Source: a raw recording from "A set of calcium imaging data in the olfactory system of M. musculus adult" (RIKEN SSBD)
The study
The authors use two-photon GCaMP imaging in living adult mice to compare activity during nasal airflow (natural breathing, artificial sniffing or continuous flow) and during odors at several dilutions, in sensory neuron cell bodies, their axon terminals, and mitral/tufted cells.

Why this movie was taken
It is one trial of a concentration series with butyric acid, 'Hex' (hexanoic acid or hexanal) and blanks; here the label reads butyric acid 1:2700. The mouse is tracheotomized, with artificial sniffing at one cycle per 0.6 s (inferred). The strip is olfactory bulb, mitral/tufted cells (dendrites in glomeruli, inferred), expressing the calcium sensor GCaMP3; the genotype is not given. Both panels show the same 509 x 24 µm strip, 0.66 µm per displayed pixel. Top: fluorescence in gray, fixed contrast, gamma 0.8, lightly smoothed. Bottom: dF/F against the mean of 48-53 s, 4 µm blur: black no change, red +30%, yellow +80%, white +150% or more, blue -25%, cyan -50%. 207 frames, 0.106 s apart, each the mean of 3 scans, cover 48.0 to 69.8 s of a 73 s recording. Stimulus times were not recorded; odor onset at about 55 s is inferred from other trials of the series. Motion and bleaching are not corrected, so tissue shifts can appear as colour changes.

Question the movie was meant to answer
Does mitral/tufted cell calcium change during butyric acid at this dilution, and if so where, when and in which direction?

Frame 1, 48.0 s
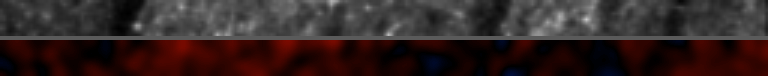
Mitral and tufted cells, the output neurons of the olfactory bulb, send apical dendrites into glomeruli, where sensory axons that generally share one odorant receptor release glutamate onto them. In other work, periglomerular and short-axon cells shape this input through inhibition, so an odor can excite the output cells of one glomerulus and suppress those of its neighbor. Airflow alone can also drive sensory neurons, partly through their mechanosensitivity, so artificial sniffing may impose a calcium rhythm every 0.6 s before any odor arrives. GCaMP3 follows spikes and synaptic input only indirectly, through slower calcium changes. The trial asks whether dilute butyric acid adds to, or subtracts from, this baseline.

The strip probably crosses several glomeruli: finely textured, GCaMP3-filled neuropil is split by dark gaps, likely periglomerular borders or vessels. The output cells are in their pre-odor state, with low but uneven calcium. The broad territory beyond the first gap and the far end sit only about 7% above their 48–53 s means, and the rest lies within about 3%. That could be one phase of the sniff cycle, spontaneous activity, or slow decline and bleaching; a single frame cannot tell.

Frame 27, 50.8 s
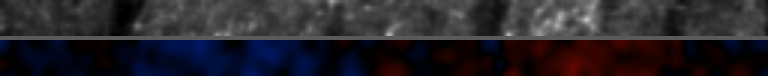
The output cells are already cycling before the odor, at the pace expected of the artificial sniffs. Calcium in every territory rises and falls about every 0.6 s, by only about 4–7% around its mean in most territories and up to 10% in the brightly textured one past the second large gap. The broad territory peaks at 48.5, 49.2, 49.8 and 50.3 s and is about 5% down at 50.8 s, while the bright territory is already about 5% up, because its cells run roughly 0.1 s ahead.

The repeated recovery argues against bleaching or slow decline, which my earlier note left open. Stable dendritic texture makes large lateral tissue shifts unlikely, though small axial ones remain possible. Airflow-driven receptor input probably sets the rhythm, since olfactory sensory neurons respond to air pressure itself (PMC8007577). Glomerulus-specific input latency or local inhibition could set the lag. Odor must therefore be judged against swings of this size.

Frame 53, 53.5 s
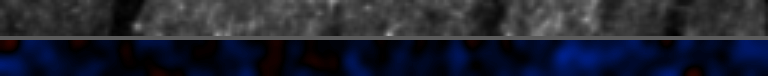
The output cells are still cycling before the inferred odor onset, and the rhythm now looks locked to the sniffs. It has kept a steady 0.60 s period, so nearly the same pattern returns after 1.8 s, or three cycles: the brightly textured territory is high while the broad one is low at 50.8 s and again at 52.6 s, and almost the whole strip is low at 51.2 and 53.1 s. At 52.1 s most territories are raised together.

The bright territory and its dim neighbor lead, the near and far ends follow by roughly 0.05 s and the broad territory by about 0.1 s, so the bright one has fallen further by 53.5 s. This strengthens the sniff-phase reading in my last note. Airflow-driven receptor input probably reaches the glomeruli with different latencies, or local inhibition shifts their timing. Motion tied to airflow or breathing could contribute, but uniform motion would not easily give this lag. The low state at 53.5 s is therefore part of the cycle, not suppression by odor.

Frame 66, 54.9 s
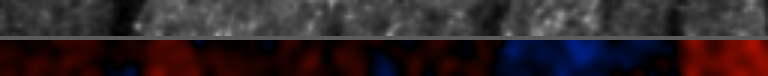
The output cells leave their sniff-locked pattern at the very end of this interval, probably because the first odor-laden sniff has arrived. The rhythm holds through the trough at 54.8 s, when the whole strip lies about 4–10% below its mean, as in earlier cycles. Within the next 0.1 s the far-end cells jump to about 14% above baseline, twice their largest pre-odor peak. The near end and the broad territory rise by 2–5%, within their ordinary swings. The brightly textured territory rebounded to just above its mean within 0.1 s of its two previous troughs, but now stays about 6% down.

The far-end rise stops sharply at the last dark gap, which suggests input to one glomerulus rather than uniform motion. A late sniff could hold back the bright territory, and so could inhibition from neighboring glomeruli. The timing fits odor onset near 55 s; one frame does not yet prove it.

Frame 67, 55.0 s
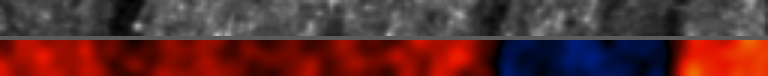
The output cells have split into excited and unexcited glomeruli within about 0.1 s, as expected if the odor-laden sniff has arrived. The far-end territory climbs from about 14% to 36% above baseline, far beyond the pre-odor swings, so its cells are probably receiving strong glutamate input from odor-activated sensory axons. The near end and the part of the broad territory closest to the second large gap reach about 20%, and the part by the first gap about 14%. All now exceed any pre-odor peak, so airflow alone is unlikely to explain them.

The brightly textured territory was due to peak now, 0.6 s after its last peak at 54.4 s, yet it stays about 7% down, as does the dimmer neuropil beside it. That depth is no more than an ordinary trough; only the timing is new. The excitation stops at the dark gaps while the dendritic texture stays put, which favors glomerular input over motion and strengthens my onset reading. Lateral inhibition may block the sniff-driven rise in the bright territory, but a delayed sniff or weaker receptor input would look the same.

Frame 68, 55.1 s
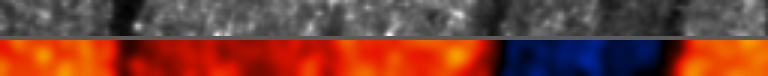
The excitation is now spreading to more output cells, and glomeruli join at different times. The far-end territory, first to rise, is slowing and sits near 47% above baseline. The near end doubles from about 21% to 44%, and the part of the broad territory closest to the second large gap from about 19% to 40%. These levels are four or more times any pre-odor peak, so the sniff rhythm alone no longer explains them, and odor drive is the likely cause.

The other part of the broad territory lags at about 24%. My earlier notes mostly treated this territory as one unit, but it probably holds at least two glomeruli with different receptor input. The stagger of about 0.1 s could reflect odor sensitivity, since weaker receptor drive usually reaches threshold later.

The brightly textured territory and its dim neighbor stay about 6–8% down, still missing their expected sniff-driven rise. Lateral inhibition recruited by the active glomeruli could hold them there, although a delayed sniff or reduced receptor input fits equally well.

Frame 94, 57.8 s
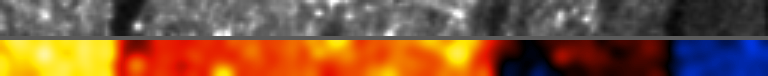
The output cells pass from a shared onset into glomerulus-specific responses. The far-end cells, first to respond, are excited only briefly: they peak near 63% at 55.5 s, cross baseline by 56.5 s and sink to about 15% below it by 57.8 s. Their sniff ripple vanishes too, while the dim neuropil next door keeps cycling, so this is probably true suppression. Receptor adaptation or presynaptic inhibition could remove the glutamate input, including its airflow-driven part; in other work, suppressed output-cell calcium nearly always came with reduced glutamate (PMC8059884). Periglomerular and short-axon inhibition remains possible.

The near-end cells peak near 107% at 56.3 s and still swing around 85–95%, consistent with input sustained across sniffs. The broad territory's two parts now differ in decay: the part by the first gap falls from about 74% to 40%, while the other holds up to 76% until 57.4 s, supporting two glomeruli.

The bright territory and its dim neighbor finally peak at 55.4 s, about 0.4 s late, then cycle every 0.6 s again, from a few percent below baseline to about 10–18% above. Their hold-down was therefore transient, and a shifted sniff explains it more simply than inhibition.

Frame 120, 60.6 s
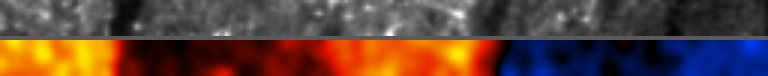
The output cells hold glomerulus-specific responses while sniffing keeps modulating them. At matching sniff phases (57.8, 59.6 and 60.3 s), calcium in the broad territory's part by the first gap falls from about 40% to 23% to 20% above baseline, and it is about 10% at 60.6 s. Its other part swings between about 35% and 70%, with peaks shrinking to 54%, and the near-end peaks weaken from about 90% to 66%. This sharpens the case for two glomeruli in the broad territory. Receptor adaptation or growing local inhibition probably ends the weaker response while stronger receptor drive sustains the others; odor offset cannot be timed here.

The bright territory and its dim neighbor are slightly raised at 57.8, 59.6 and 60.2 s but low at 58.8 and 60.6 s, as expected if sniff input still reaches them. The part by the first gap moves with them, while the near end and the more active part peak about 0.2 s later, a lag much longer than before the odor. That argues against uniform motion and suggests slower odor-driven input to these cells. The far-end cells stay about 15% down with no sniff ripple at all. Baseline drift could dim them but would not erase the rhythm, so suppression is the better reading.

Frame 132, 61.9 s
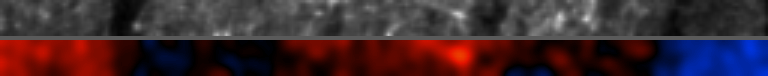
The odor-excited output cells are losing their drive, and both sustained glomeruli fade together. From trough to trough of the sniff rhythm (60.7, 61.3 and 61.9 s), calcium in the near-end cells falls from about 51% to 37% to 18% above baseline, and in the active part of the broad territory from about 35% to 26% to 13%. Their peaks drop as well, the near end from 61% at 61.0 s to 46% at 61.5 s, so this is not just a sniff trough. After seconds of different decay rates, this shared fall suggests that odor input ended near 61 s, about 6 s after onset, with GCaMP3 probably lagging the firing. Common adaptation remains possible.

The part by the first gap settles around baseline. The bright territory still rises at 60.8 and 61.4 s, one sniff cycle apart, so airflow probably still drives its cells.

The far-end cells stay 15–17% down, without a sniff ripple, as excitation fades. Their suppression therefore outlasts the start of the decline.

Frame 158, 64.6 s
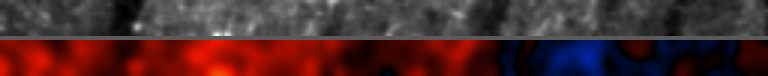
The output cells are moving toward their pre-odor state, each glomerulus on its own course. Near-end sniff peaks drop from about 30% above baseline at 62.1 s to 19% at 64.5 s, and those of the active part of the broad territory from about 19% to 10%. The steep fall of my last note thus gives way to a slower tail, as expected of clearing odor or slowly decaying calcium.

The far-end cells are flat at about 15–16% down until 62.5 s. Their sniff ripple then returns and grows, peaking near −12% at 62.7 s, −8% at 63.3 s, −4% at 64.0 s and just above baseline by 64.5 s. This recovery weakens the drift or bleaching explanation and favors suppression that outlasts odor drive, ending as receptor input recovers or local inhibition fades.

The part by the first gap dips to about 6% down at 62.5 s, then its peaks climb to about 20% at 64.6 s, twice any pre-odor peak. Its airflow response may be enhanced, or its baseline raised. The bright territory sinks instead: its peaks slide from about 11% above baseline at 62.6 s to 2% below, and its troughs to 12% below. Inhibition could explain this, but a small focus shift remains possible.

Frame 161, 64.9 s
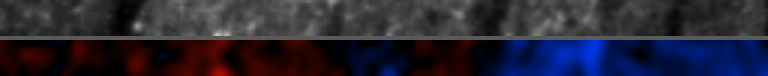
The output cells fall together into the trough between sniffs, so the shared airflow rhythm again outweighs their odor-specific differences. From 64.6 to 64.9 s, calcium drops from about 17% to 3% above baseline in the near-end cells and from about 20% to 5% in the part by the first gap. The once-active part ends near baseline. The bright territory deepens to about 13% down and is already falling at 64.7 s, while the part by the first gap is still high. This matches its pre-odor lead and fits glomerulus-specific input timing better than uniform motion, although axial movement could add to the common drop.

The far-end cells return to about 9% down, so part of their return to baseline at 64.6 s was a sniff peak. Still, this trough is shallower than those near 63.8 s (13%) and 64.4 s (11%). These cells had lost their rhythm during the odor, so the growing swing suggests that airflow drive is reaching them again, as receptor input recovers or inhibition eases.

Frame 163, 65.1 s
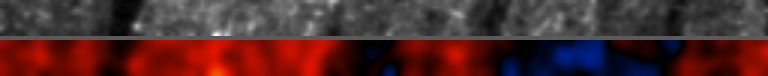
The output cells rise with the next sniff, and the far-end cells now take part fully. Their calcium goes from about 9% below baseline at 64.9 s to 3% below at 65.0 s and 12% above it at 65.1 s, a larger swing than any before the odor. During the odor they stayed low at every phase, so this suggests that their suppression has largely lifted and airflow-driven input excites them again. It also makes drift or bleaching a poor main explanation for their earlier low. Rebound after inhibition, or traces of odor, could add to the rise.

The near-end cells climb from about 3% to 15% and the part by the first gap from about 5% to 21%. Both peaks exceed the pre-odor maxima of about 5% and 9%, so these cells have not fully returned to their earlier state; lingering odor, slow calcium decay or a changed airflow response could each explain this. The once-active part rises only to about 8%. The bright territory recovers to about 2% down by 65.0 s, then turns down again while its neighbors keep rising, consistent with its earlier sniff phase. This stagger argues against uniform motion, although its low average level could still reflect inhibition or a small focus shift.

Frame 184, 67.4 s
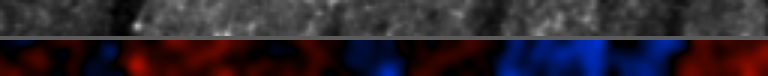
The output cells stay under sniff control, while the far-end glomerulus answers each sniff more strongly than the last. Its peaks climb from about 12% above baseline at 65.1 s to 23% at 65.8 s, 30% at 66.4 s and 37% at 67.0 s, and its troughs from about 5% below baseline at 65.6 s to 10% above at 67.4 s. Because both rise steadily and stop at the last dark gap, this is probably a gradual gain in real input to one glomerulus rather than a chance burst. Recovering receptor neurons, released inhibition or traces of odor acting on a sensitive glomerulus could each produce it.

In the near-end cells calcium swings between about 2% and 19%, and in the part by the first gap between about 6% and 24%, so both run above their pre-odor ranges.

The bright territory still follows the sniffs, from about 2–5% below baseline at its early peaks to 15–17% below in troughs, on a baseline that has sunk by about 10%. Delayed inhibition could hold it down, but a slow focus shift could mimic that.

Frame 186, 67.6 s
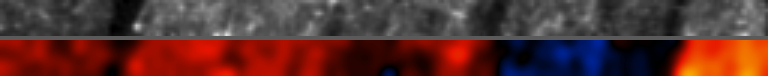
The far-end cells continue their sniff-by-sniff growth with a still larger response. Their calcium climbs from about 10% above baseline at 67.4 s to 27% at 67.5 s and 45% at 67.6 s, against a peak of 37% one cycle earlier at 67.0 s. A chance spontaneous burst is unlikely with this timing. Airflow-driven input may be meeting less inhibition, or receptor neurons may still be recovering. Residual odor also fits: this glomerulus responded first, so traces might still excite it without recruiting the suppression seen earlier.

The near-end cells rise to only about 15% and the part by the first gap to about 21%, as in the preceding sniffs, so the growth is glomerulus-specific and stops at the last dark gap.

The bright territory recovers from about 10% to 3% down by 67.5 s, then falls to 7% down while the others keep rising. Its early sniff input therefore persists on a lowered baseline, which inhibition or a slow focus shift could cause.

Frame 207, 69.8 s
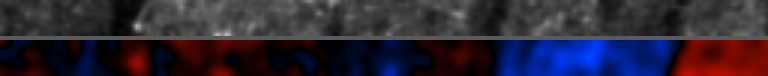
The output cells have settled into a sniff-locked state that differs from the pre-odor one. The growth of the far-end responses levels off: they peak near 51–52% above baseline at 68.2, 68.8 and 69.4 s and fall only to about 15–18% in troughs, the last at 69.8 s. Because the response no longer changes, brief rebound looks unlikely; a lasting release from inhibition, recovered receptor neurons with a stronger airflow response, or steady traces of odor remain possible.

The near-end cells swing between roughly baseline and 15%, and the part by the first gap between about 3% and 24%, so their strong odor excitation has ended but both still peak above their pre-odor range. The bright territory and its dim neighbor still follow the sniffs, but on a lowered baseline: the bright one is about 6% down at peaks and 15–18% down in troughs. Lateral inhibition could link these opposite shifts. The dendrites have moved sideways by no more than about 0.3 µm, yet a slow axial tilt could mimic them.

Overall, this trial supports strong but glomerulus-specific excitation, with suppression following excitation at the far end; the late shifts cannot be firmly assigned to odor.

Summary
Mitral and tufted cells receive odor-specific input from sensory axons in glomeruli, and local inhibitory circuits shape that input. Until 54.8 s, dendritic calcium cycled every 0.60 s by about 4–10%, matching the inferred sniff. The bright territory led the broad one by about 0.1 s, so airflow probably drives these cells at glomerulus-specific times.

From 54.9 s the cells broke this pattern, probably at the first odor-laden sniff. The far-end cells rose first, peaked near 63% at 55.5 s, then sank to about 15% below baseline by 57.8 s and lost their sniff rhythm. The near-end cells reached about 107% and faded slowly. The broad territory split into a part by the first gap that was down to about 10% by 60.6 s and a part that stayed active. Excitation fell steeply from about 61 to 62 s, then tailed off. From about 62.7 s the far-end rhythm returned and grew with each sniff, leveling off near 50% after 68 s, while the bright territory's baseline sank by about 10%.

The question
Largely answered. Calcium changes by glomerulus at the inferred odor onset, far beyond the pre-odor swings. It rises at the near end, across the broad territory and briefly at the far end (54.9–55.5 s), stays raised at the near end and in one part of the broad territory (60.6 s), and falls below baseline at the far end (57–62.5 s). A blank trial of the same strip shows no comparable response, only shifts of about 2–8% between roughly 55 and 61 s. Trials at 1:900 and 1:100 repeat the same order: far end first, near end sustained, far end then suppressed. Odor is therefore the likely cause.

The bright territory shows no clear excitation. Its missed rise at onset is not firm evidence for inhibition: its rhythm simply resumes about 0.4 s late, in all three butyric acid trials but not in the blank, which fits a shifted sniff. The late shifts (67–69.8 s) are absent or much smaller in the blank, so bleaching common to all trials is unlikely, but slow axial movement or residual odor could contribute. Neither stimulus nor sniff times were recorded.

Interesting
1. The far-end cells respond first, yet turn to suppression within about 2 s and stop following the sniffs. In the 1:900 and 1:100 trials this suppression lasts to the end of the record, whereas here it lifts from about 62.7 s, so it seems to last longer with stronger odor. Receptor adaptation or loss of glutamate input may cause it; in other work suppressed output-cell calcium nearly always came with reduced glutamate (PMC8059884), though local inhibition remains possible. Confidence in the sequence is high, in the mechanism low. Imaging the sensory axon terminals of the same glomerulus, with and without GABA receptor block, would separate these.

2. The part by the first gap responds more to weaker odor: on average about 60% here at 55.4–57 s, against about 30% at 1:900 and 4% at 1:100. Inhibition that grows with concentration could do this, as proposed for other output-cell glomeruli (PMC11908152), but there is one trial per dilution and file numbers suggest they ran from strong to weak, so recovery over time is not excluded. Confidence is low to moderate. Randomized, repeated dilutions would test it.

3. After the odor the far-end sniff responses grow steadily to about 50%, while the bright territory sinks. Altered inhibitory balance, recovering receptor neurons or residual odor could explain this; tilt could mimic opposite shifts. Confidence is low to moderate. Repeated trials with longer clean-air periods and a calcium-independent reference label would test it.

